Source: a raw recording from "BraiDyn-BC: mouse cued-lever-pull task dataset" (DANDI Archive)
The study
Mice expressing GCaMP6s in excitatory neurons learned over 15 sessions to pull a lever with the right forelimb after a tone for water, while the dorsal cortex was imaged. The collection was made to relate cortex-wide activity to movement and to behavioural change during learning; the mice were also imaged at rest and during sensory stimulation under anaesthesia.

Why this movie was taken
It is a resting-state recording after training day 1, without tones or rewards, in a satiated, awake, head-fixed female (VGluT1-Cre::Ai162, 153 days old), free to pull the lever. Imaging is through the intact skull; signals are population activity, not single cells. Left panel: blue-excited fluorescence, fixed contrast. Right panel: blue minus violet dF/F, reducing blood-flow signals (some remain on vessels), relative to each pixel's 25th percentile in this clip; black -5.5%, white +47%. Olfactory bulbs top, visual cortex bottom, left hemisphere left. The clip runs 0-59.4 s, 199 frames, each averaging 9 raw frames (about 0.3 s), so faster events are blurred. Scale not recorded. Lever pulls: 11.4-14.3, 22.8-25.3, 30.1-34.8, 50.5-53.7, 57.7 and 59.2 s, intermittent within these spans; no licks detected. Load-sensor movement is highest at 30-36 s, with smaller rises at 2-10, 22-26 and 50-52 s. The excerpt was not chosen for content.

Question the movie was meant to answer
How does activity across the dorsal cortex vary over time and place at rest, and does it relate to spontaneous movements and lever pulls?

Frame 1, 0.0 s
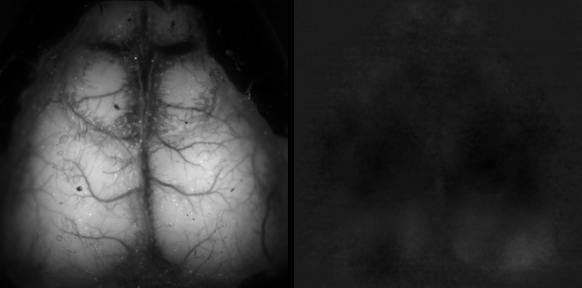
Glutamatergic neurons of the dorsal cortex carry GCaMP6s, which brightens when spiking lets calcium into the cell, so each patch here sums the activity of many cell bodies and their processes in the tissue seen through the skull. The raw fluorescence shows both hemispheres from the olfactory bulbs, past frontal motor and central somatosensory cortex, to visual cortex. Haemoglobin darkens the midline sinus and the branching surface veins, which is why the violet signal is subtracted. These areas are linked by long-range, callosal and thalamic connections, and in other awake mice neuromodulators released with arousal and movement shift activity across all of them. GCaMP6s decays over about a second, so brief bursts will appear prolonged. With no tones or rewards, the recording asks how much activity arises internally and how much accompanies movement and lever pulls.

The cortex starts in a low-activity state, with no pull under way. The dF/F is near or slightly below its reference over central, probably somatosensory, cortex of both hemispheres, while posterior cortex is modestly more active, most clearly in lateral visual areas on the right. That weak asymmetry could be ongoing visual activity or the tail of an earlier event; one frame cannot tell.

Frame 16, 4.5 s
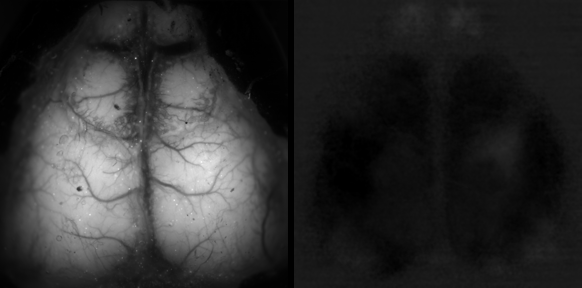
The cortex produces two brief, nearly synchronous activations of both hemispheres, with no lever pull. Small patches come first, by 0.6 s, in right lateral visual cortex and in left frontal and lateral, probably somatosensory, areas. A surge then fills both hemispheres within one frame at 0.9 s, holds at 1.2 s and fades through 1.5 s; it is strongest in medial frontal cortex (about +20%) and weakest in posterior visual areas. Most cortex is below reference by 2.1 s, while posteromedial, probably retrosplenial, cortex is active at 2.4 s. A second surge of similar strength and pattern builds at 2.7 s, peaks at 3.0 s and is gone by 3.6 s.

Callosal and thalamocortical coupling probably synchronises the hemispheres. The second surge falls within the 2-10 s movement rise but the first precedes it, so movement or arousal could contribute without being required; both could be spontaneous synchronous events. Their fall is quick for GCaMP6s, so residual blood-flow or motion signal may contribute.

The olfactory bulbs brighten from 1.2 to 3.6 s and outlast the cortical surges, perhaps reflecting sniffing. By 4.5 s lateral cortex is below reference, while a weak local patch, probably somatosensory, remains active on the right.

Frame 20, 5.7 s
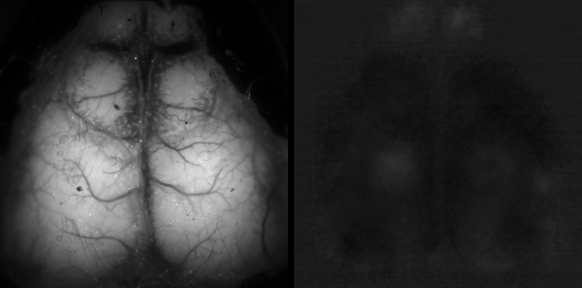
Excitatory neurons across both hemispheres fire in a third cortex-wide surge, less than two seconds after the one at 3.0 s and again without a lever pull. It rises within one frame at 4.8 s, too fast to reveal an origin. It is strongest in paired central patches, probably hindlimb and trunk somatosensory cortex, and weaker in parts of posterior visual and frontal cortex. The raw fluorescence brightens too, so subtraction alone does not create it.

The signal roughly halves by 5.1 s and is nearly gone by 5.7 s, a graded decay that suggests a brief synchronous burst followed by calcium clearance. The left central patch persists longest, with a fainter right counterpart and a small right lateral focus.

The body-area emphasis and the 2-10 s movement rise fit limb or postural feedback, but do not prove it. Some other GCaMP6 mouse lines show large, brief, bilaterally symmetric interictal-like events (PMC5604087); without electrical recording, that remains possible. The olfactory bulbs gain only about 2%, one frame later, so the surge is largely confined to neocortex.

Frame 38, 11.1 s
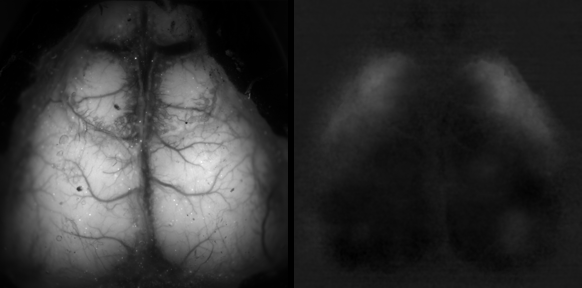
Excitatory neurons across both hemispheres fire in a fourth surge, and activity then becomes regional and moves forward just before the first lever pull. After the surge at 4.8 s both hemispheres fall well below reference by 6.6 s, perhaps through reduced firing, though the delayed blood-volume rise that follows activity could add to it if incompletely subtracted. From this low, and without a pull, the surge at 6.9 s rises within one frame, strongest in posterolateral and visual cortex on both sides and in right lateral cortex. Its last trace at 7.5 s has gone by 8.4 s. The weighting has moved away from the central patches that led at 4.8 s.

From 9.0 to 9.6 s the paired central patches, probably hindlimb and trunk somatosensory cortex, activate again while lateral frontal cortex stays low. Their recurrence within the movement rise strengthens the case for postural or limb feedback. They fade by 10.2 s as anterolateral bands emerge, which are brightest at the frontal end by 11.1 s, in probable anterolateral motor and orofacial sensorimotor cortex.

The pull starts at about 11.4 s, so this could be preparation. But its near symmetry is not specific to the right forelimb, and mouth movements without detected licks are possible. The olfactory bulbs fall as the anterolateral bands emerge, perhaps because sniffing changes.

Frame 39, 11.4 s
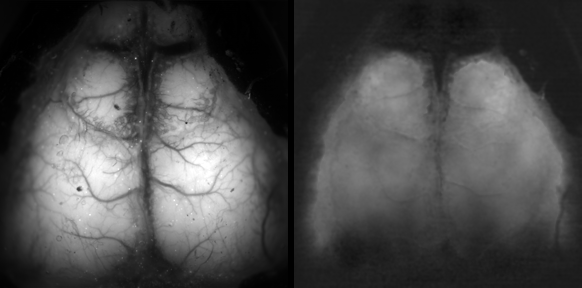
Excitatory neurons across both hemispheres fire in a fifth cortex-wide surge, this time as the first lever pull begins. Within one frame, activity that was confined to anterolateral cortex spreads to medial frontal, central and lateral areas. It stays strongest frontally and in right lateral, probably orofacial or whisker somatosensory, cortex, while the most posterior visual cortex barely responds. The olfactory bulbs stay low, so the surge is again largely neocortical.

The frontal bias continues from the preceding frame and differs from the central emphasis at 4.8 s. It could reflect recruitment of motor networks, with callosal and thalamic pathways probably helping to spread it, but the surge at 0.9-1.2 s was also frontally weighted and spared visual cortex without a pull. A right-forelimb command alone should favour left sensorimotor cortex, but the right is at least as active, so arousal, whole-body adjustment or facial movement may dominate. This may therefore be a spontaneous event that coincided with or helped trigger the pull. At 0.3 s per frame, the order of surge and pull cannot be resolved.

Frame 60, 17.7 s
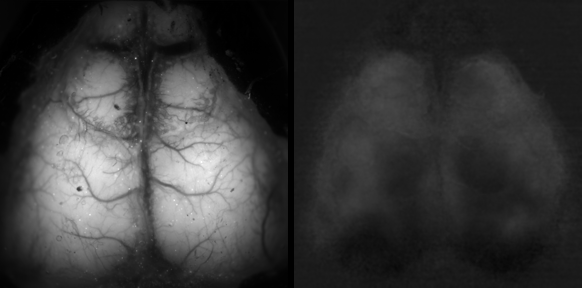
The cortex passes from a post-surge low into a sixth cortex-wide surge, then into regional activity. The fifth surge has gone by 12.6 s, leaving weak visual activity, and by 13.5 s most cortex is below reference. One left central patch, probably limb somatosensory cortex, is active from about 12.9 to 13.8 s, between two pulls; it lies opposite the pulling forelimb but appears a second after the first pull ends, so limb feedback is only one possibility, and a similar patch appeared without pulls.

Anterolateral bands light up on both sides at 14.1 s, as at 11.1 s, around the brief pull at 14.3 s. The surge at 14.4 s follows; it now includes posterior visual cortex but is weaker in the central patches. By 15.6 s activity concentrates in paired posterior visual bands and left lateral, probably whisker, cortex; by 16.8 s it is in right lateral and medial frontal cortex. This suggests shifting visual, whisker or internally generated activity, without a pull.

By 17.7 s only weak frontal and lateral activity remains. The central patches stay low after the pull, consistent with quieter limbs, though incompletely subtracted blood volume could contribute.

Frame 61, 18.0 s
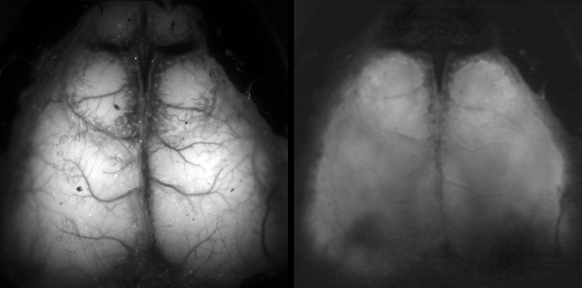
Excitatory neurons across both hemispheres fire in a seventh cortex-wide surge, which rises within one frame and has no lever pull. Activity is strongest in paired frontal, probably motor, cortex and along the lateral, probably whisker or orofacial, margins, where weak activity was already present at 17.7 s. The central limb patches join only moderately, and posterior visual cortex stays low, especially on the right. The network may therefore have ignited from regions that were already more excitable, with callosal and thalamic pathways probably spreading the firing, though its origin is too fast to resolve.

This pattern resembles the surge at 11.4 s, so an anterolateral lead and emphasis do not require a pull. The surge also falls outside the main load-sensor rises, favouring an internally generated or arousal-linked event, or a whisker or facial movement the sensor would miss. The interictal-like alternative also remains open: in affected GCaMP6 lines such events are bilateral, largest in anterolateral cortex and often weak or absent in visual cortex (PMC5604087). The olfactory bulbs again stay low.

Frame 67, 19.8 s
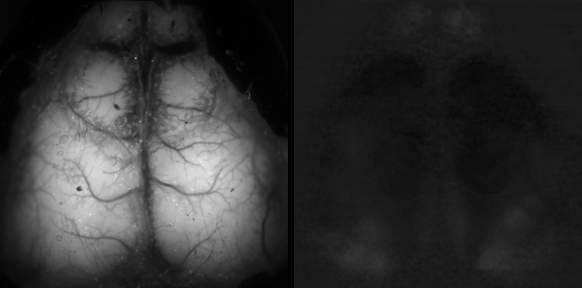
The seventh surge ends and the cortex's spatial balance reverses: frontal motor areas, the most active at 18.0 s, become among the quietest, while posterior visual areas, the least active, become the most active. Firing probably stays high through 18.3 s, since the signal holds before more than halving at 18.6 s and nearly disappearing by 18.9 s. Anterolateral cortex and a right posterolateral focus, perhaps whisker or auditory cortex, fade last.

Most frontal and central cortex is below reference from 19.2 s, probably through inhibition and adaptation after the burst, though incompletely subtracted blood volume could contribute. Paired visual patches and midline, probably retrosplenial, cortex rise modestly by 19.5 s and weaken by 19.8 s. Visual cortex was largely spared by the surge, so it may be less adapted; retrosplenial-visual and sensorimotor networks may also tend to alternate. A similar posterior phase followed the surge at 14.4 s, with no pull during either phase. The olfactory bulbs recover slightly as neocortex quiets.

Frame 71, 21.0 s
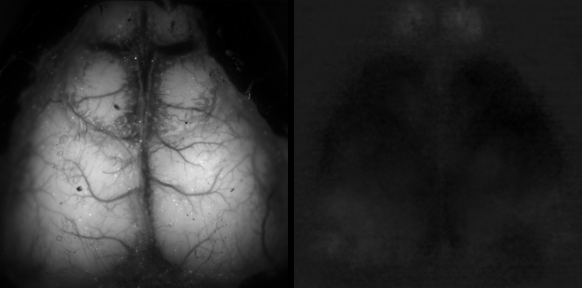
Excitatory neurons across both hemispheres fire in an eighth cortex-wide surge, without a pull and outside the main load-sensor rises, and as at 6.9 s posterior cortex leads in strength. At 20.1 s activity peaks in paired posterior visual areas, especially on the left, with a clear medial edge against weaker, probably retrosplenial, cortex. Frontal and central areas join less strongly, apart from a medial frontal patch.

Visual cortex was already modestly active at 19.8 s and largely spared by the seventh surge, while frontal cortex had just fired strongly. This supports the idea that each surge is weighted by local excitability and recovery from the last, though visual input or arousal could also contribute.

The signal falls through 20.4 s, leaving weak posterior and medial frontal activity at 20.7 s. By 21.0 s most cortex is below reference, now including retrosplenial cortex, so no strong posterior phase follows. The olfactory bulbs brighten as neocortex quiets, perhaps with sniffing.

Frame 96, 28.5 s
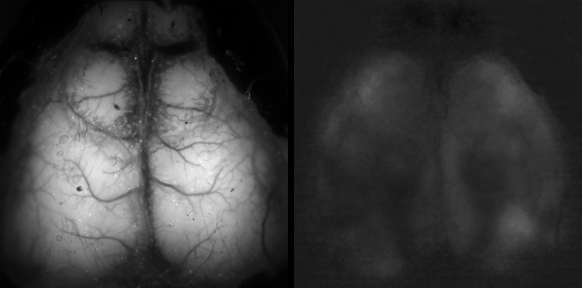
Excitatory activity moves from anterolateral frontal cortex into sensorimotor cortex as the second pull and a body movement begin. Frontal areas rise modestly at 22.2 s, shortly before the pull, while left lateral cortex is below reference. By 23.4 s both hemispheres are active, most strongly in lateral and central somatosensory cortex. Faint vessel edges suggest some motion or blood-flow residue. By 24.6 s activity concentrates in the paired central limb and trunk patches, with weaker visual activity, and the olfactory bulbs brighten, perhaps with sniffing.

The patches are still weakly active at 26.1 s and gone by 27.3 s, outlasting the brief surges and matching the 22-26 s movement rise. Such paired activation was missing during the first pull, which had little load-sensor movement, so postural and limb feedback explains it better than the right-forelimb command alone.

By 28.5 s, without a pull, anterolateral frontal, right lateral visual and right midline, probably retrosplenial, cortex are active while the central patches are quiet. This may be internal activity or an early change before the next movement.

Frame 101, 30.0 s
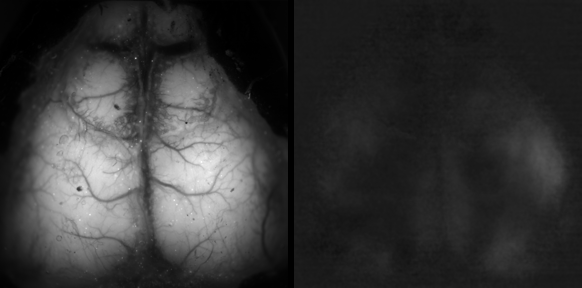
Excitatory activity shifts from anterolateral frontal cortex to lateral somatosensory cortex over about a second, then becomes one-sided. The paired frontal areas hold through 28.8 s and weaken at 29.1 s, leaving lateral bands in both hemispheres. The left band then fades, while a right focus, probably whisker or neighbouring orofacial somatosensory cortex, strengthens and remains dominant at 30.0 s. This gradual handover differs from the abrupt surges. It could be a spreading wave or successive recruitment of connected motor and sensory areas; asymmetric left whisker or facial input could explain the right bias.

Retrosplenial activity, at first mainly right-sided, becomes clearly bilateral at 29.1 s and then fades, while visual activity weakens. Retrosplenial and lateral sensory networks are thus briefly active together, so their alternation is not strict.

The third pull starts at about 30.1 s, yet left forelimb cortex shows no strong focus beforehand. Any preparation for the right forelimb may be weak, too brief, or earlier in the frontal phase, which was nearly symmetric.

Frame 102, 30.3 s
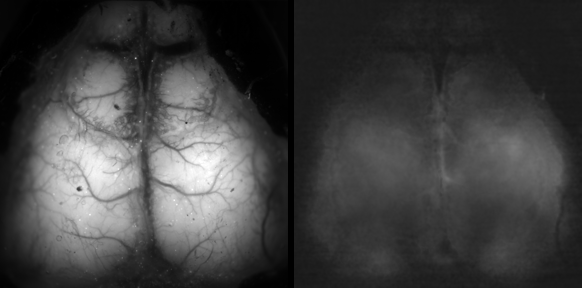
Excitatory neurons in somatosensory cortex of both hemispheres become active together as the third pull and the strongest movement bout begin. Within one frame the right lateral focus extends medially, probably into limb cortex, and a broad left counterpart appears where there had been only a faint patch. Posterior visual areas rise less, and frontal motor cortex stays comparatively weak, unlike in the frontally weighted surges at 11.4 and 18.0 s.

This sensory emphasis resembles the second pull and fits limb, trunk and whisker feedback from whole-body movement, with arousal probably adding the weaker rise elsewhere. The left side, opposite the pulling forelimb, is still no stronger than the right, so a right-forelimb command alone explains it poorly. Pull and activity begin too close together to order.

The midline sinus and a right-sided vein stand out sharply, indicating brain motion or residual blood signal; part of the diffuse rise, including the slight one in the olfactory bulbs, may therefore not be neural.

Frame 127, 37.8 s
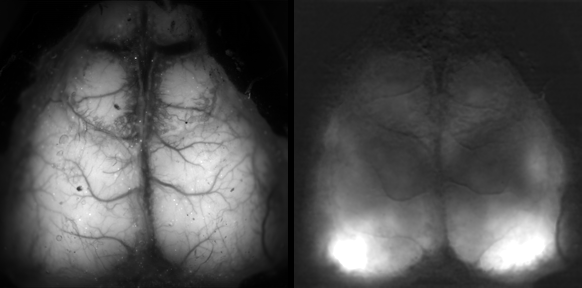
Excitatory neurons in limb and trunk somatosensory cortex stay active through the movement bout, then hand over to visual cortex as it ends. The diffuse rise at 30.3 s sharpens by 31.5 s into strong paired central patches, with small medial frontal, probably secondary motor, foci. The patches persist through 34.2 s and have roughly halved by 35.4 s, just after the pull span ends. No abrupt cortex-wide surge interrupts the bout. The patches last seconds rather than one burst, and the right is at first the stronger (about +35% against +29% at 31.5 s), on the same side as the pulling forelimb, which strengthens the case for whole-body sensory feedback with ongoing motor drive. The olfactory bulbs are active over the same period and drop by 35.4 s, consistent with sniffing during movement.

Posterior visual areas, only modestly active during the bout, rise by 36.6 s and exceed the display range by 37.8 s, their strongest response so far, while central cortex falls quiet. Visual input, lingering arousal or internally generated activity could drive this; similar but weaker posterior phases followed surges without movement. Vein edges suggest some blood-flow or motion residue, but cannot readily explain such broad, paired activation.

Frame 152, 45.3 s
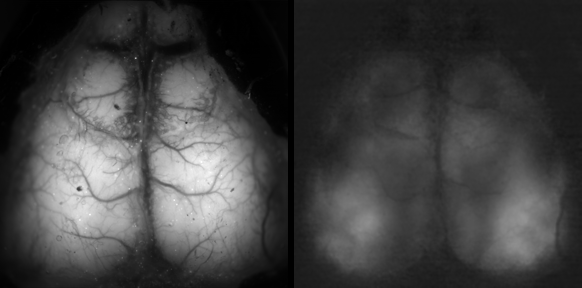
Excitatory activity cycles between cortical regions after the visual peak, and both hemispheres then fire in a cortex-wide surge, the first since 20.1 s, with no pull or main load-sensor rise. Visual cortex is still strongly active at 39.0 s but joins a modest, widespread level by 40.2 s, so its response lasts longer than the brief surges. By 41.4 s activity is strongest in paired frontal motor and anterolateral, probably orofacial, cortex. It eases by 42.9 s, while left lateral, probably whisker, cortex strengthens by 43.5 s. At 43.8 s the surge doubles the cortical average within one frame, from about 10 to 22%. It is strongest in lateral cortex, especially on the left, then in frontal cortex, and barely adds to posterior visual cortex. The signal halves by 44.1 s, then narrows to posterolateral visual and neighbouring association areas, first on the left and by 45.0-45.3 s on both sides.

The frontal-to-lateral shift resembles the handover before the third pull, so such a sequence need not lead to a pull. It could be a travelling wave or successive recruitment; undetected whisking remains possible. No surge occurred during the two strongest movement bouts, so sustained movement or arousal may suppress them. The central limb and trunk patches stay among the quietest cortex until the surge recruits them, supporting their link to body movement, though residual blood volume may deepen the low. The olfactory bulbs also stay low.

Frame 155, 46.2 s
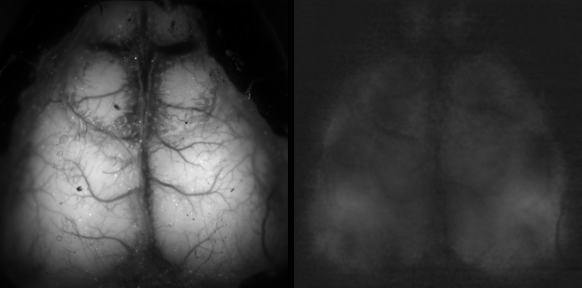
Excitatory neurons across both hemispheres fire in another brief cortex-wide surge, 1.8 s after the last, without a pull and outside the main load-sensor rises. Weaker frontal and central activity joins the posterolateral foci at 45.3 s, and the cortical average then jumps from about 9 to 26% at 45.6 s, also brightening the raw fluorescence. The surge is strongest in paired posterolateral cortex, where the preceding sequence had arrived. The right side exceeds the display range. Frontal and central areas join more evenly, while the olfactory bulbs stay low.

This again fits a surge weighted by pre-existing local activity. Simple addition to that activity is not the whole explanation, because the peak lies somewhat anterior to the focus at 45.3 s, probably in higher visual, auditory or neighbouring association cortex. A sound or visual input could contribute, as could an internal or interictal-like burst.

The signal roughly halves by 45.9 s and leaves only weak posterolateral activity at 46.2 s. That is fast for GCaMP6s clearance, so the caveat about residual non-neural signal remains. The olfactory bulbs change by only 1-2% throughout, without the rebound seen after some earlier surges.

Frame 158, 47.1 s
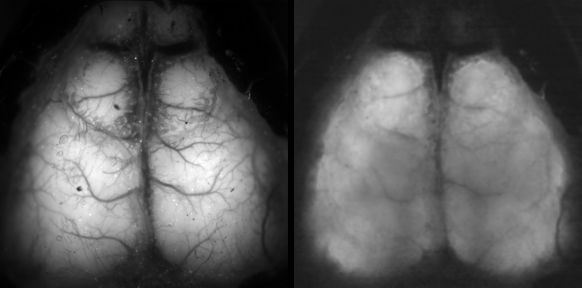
Excitatory neurons in visual cortex of both hemispheres fire first, and about 0.3 s later the whole dorsal cortex joins in another surge, without a pull and outside the main load-sensor rises. After a brief return to or below reference at 46.5 s, paired posterolateral visual areas light up strongly and almost alone at 46.8 s. By 47.1 s they remain active, while frontal motor and left anterolateral cortex jump from near or below reference to the strongest levels. Central limb cortex joins moderately and the olfactory bulbs stay low.

This is the clearest focal lead before a surge so far. Visual firing may have recruited frontal cortex through corticocortical or thalamic routes, but a shared arousal or brainstem drive reaching visual cortex first is also possible, as is an interictal-like burst. Since quiet frontal cortex now leads in strength, pre-existing local activity is a weaker predictor of a surge's weighting than I suggested.

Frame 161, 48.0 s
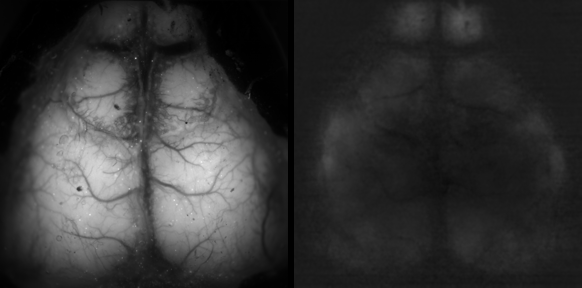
Excitatory neurons across both hemispheres quieten together after the visual-led surge, and no lever pull follows. The calcium signal drops by roughly half or more in each 0.3 s frame, so firing probably stopped soon after 47.1 s and GCaMP6s is mostly reporting calcium clearance. This is again fast for the sensor, so the earlier caveat stands. By 48.0 s central limb and midline cortex are at or just below reference, which may involve inhibition and adaptation, with incompletely subtracted blood volume a possible contributor.

Paired lateral bands, probably whisker or orofacial somatosensory cortex, fade last. They may keep firing through facial input or local recurrent activity. Visual cortex, which led the surge, retains only a faint trace, so leading did not mean lasting longer.

The olfactory bulbs rise steadily as neocortex quiets, slightly more on the right, and become the most active region. A bulb rise also followed the surges at 0.9 and 20.1 s but not the one at 11.4 s. It could reflect sniffing after the surge or, more speculatively, release from cortical feedback that drives inhibition in the bulb.

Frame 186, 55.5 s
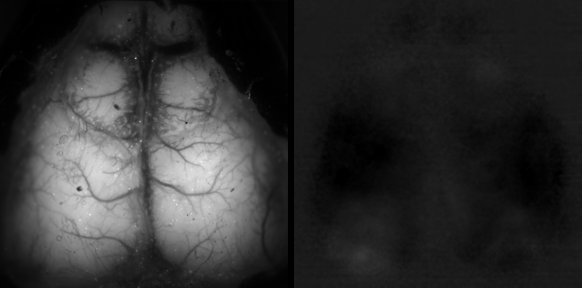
Excitatory neurons in limb and trunk somatosensory cortex respond to the fourth pull and its body movement, then both hemispheres fire in a cortex-wide surge as the lever is pulled again. Most of cortex sinks below reference by 49.2 s and remains low at 50.4 s, just before the pull, with only the central patches back near reference. No frontal lead is visible, unlike before earlier pulls, so frontal activity is not a consistent preparatory sign.

The paired central patches are strong from 50.7 to 51.9 s, with weaker medial frontal and visual activity and brighter olfactory bulbs. They fade to a few percent by 52.8 s, after the 50-52 s movement rise, so they follow whole-body movement better than the lever.

Weak, right-biased frontal and lateral activity appears at 53.1 s, and the surge follows at 53.4 s, just after a pull starts at 53.3 s. It is strongest in lateral cortex and spares posterior visual cortex. A right focus, probably forelimb somatosensory cortex, and anterolateral bands outlast it to 54.3 s; the focus lies on the same side as the pulling forelimb, so feedback from that limb explains it poorly. The pulls at 11.4 and 14.3 s also came with surges, whereas those within movement bouts did not, so a surge may provoke a small pull, or both may share an arousal drive. Most cortex is then low until a faint left visual patch at 55.5 s.

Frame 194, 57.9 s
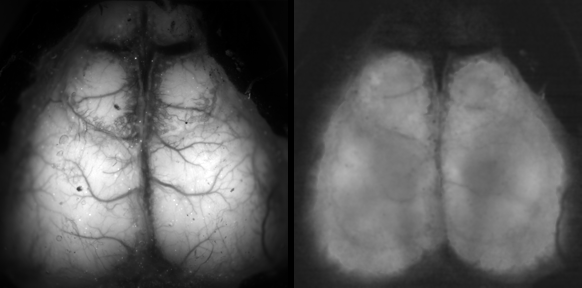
Excitatory neurons build up activity in frontal and retrosplenial cortex over about two seconds, then both hemispheres fire in a cortex-wide surge around the brief pull at 57.7 s. Paired frontal motor areas and weaker lateral areas switch on at 55.8 s. Frontal activity then fades as midline, probably retrosplenial, cortex strengthens by 56.4 s. At 57.0 s anterolateral, probably orofacial and motor, bands flare in both hemispheres while retrosplenial cortex stays active, further evidence that these networks need not alternate.

By 57.6 s nearly all neocortex is active, most strongly in lateral, probably whisker, cortex, and visual cortex joins too. The signal holds through 57.9 s, suggesting that firing continues.

The anterolateral lead resembles the first pull and could be preparation, but its symmetry and the similar pull-free surges argue against a specific forelimb command. The central limb and trunk patches remain comparatively weak, consistent with little whole-body movement. The olfactory bulbs stay low until a slight rise at 57.9 s; sharp vein edges suggest some non-neural contribution.

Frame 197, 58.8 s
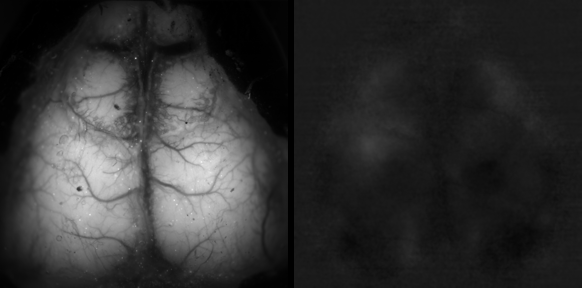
Excitatory neurons across both hemispheres stop firing together after the surge, and sensorimotor cortex becomes asymmetric between two brief pulls. The calcium signal falls by more than half per frame through 58.2 and 58.5 s, again fast for GCaMP6s, so the residual non-neural caveat stands. By 58.8 s much of posterior visual cortex and the right central limb and trunk patch are at or below reference, the latter having been weak even during the surge; inhibition and adaptation are likely, with blood volume possibly contributing.

A left focus, probably forelimb or neighbouring somatosensory cortex, outlasts the surge without a clear right counterpart, alongside a fainter right anterolateral band. The focus lies opposite the pulling forelimb, so it could carry feedback from the 57.7 s pull or activity preceding the one at 59.2 s. But the surge at 53.4 s, also with a pull, left a focus in nearly the matching place on the right, and the left patch at 13.2 s lay further back and nearer the midline. The link to the pulling limb is therefore tentative. The olfactory bulbs barely rise, so their rebound after surges is not consistent.

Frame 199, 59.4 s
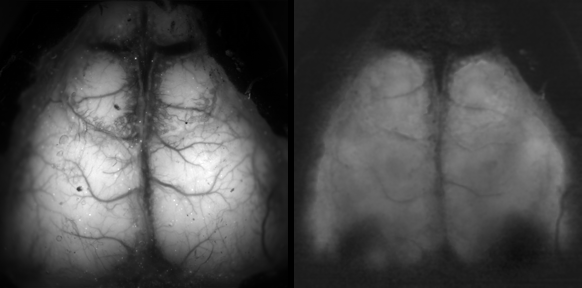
Excitatory neurons across most of both hemispheres fire in a final cortex-wide surge around the brief pull at 59.2 s, building over two frames rather than one. By 59.1 s frontal, central and lateral cortex rise modestly while the left somatosensory focus strengthens; by 59.4 s the surge engulfs it, with right lateral, probably whisker, cortex and paired frontal areas strongest. The left focus precedes the pull, so preparation is possible, though feedback from the last pull remains so too.

Paired visual patches stay near or below reference, perhaps still suppressed after joining the last surge. Yet the right central limb patch, equally low at 58.8 s, does join, so local recovery alone cannot explain the sparing. The olfactory bulbs stay low, and sharp vessel edges suggest some non-neural signal.

Across this clip, sustained limb-area activity follows body movement most consistently. None of the surges falls in the two strongest movement bouts, and most have no pull, suggesting substantial internal or arousal-linked drive. Yet all five pulls outside movement bouts came within about one frame of a surge, so a surge and a small forelimb movement may share a trigger.

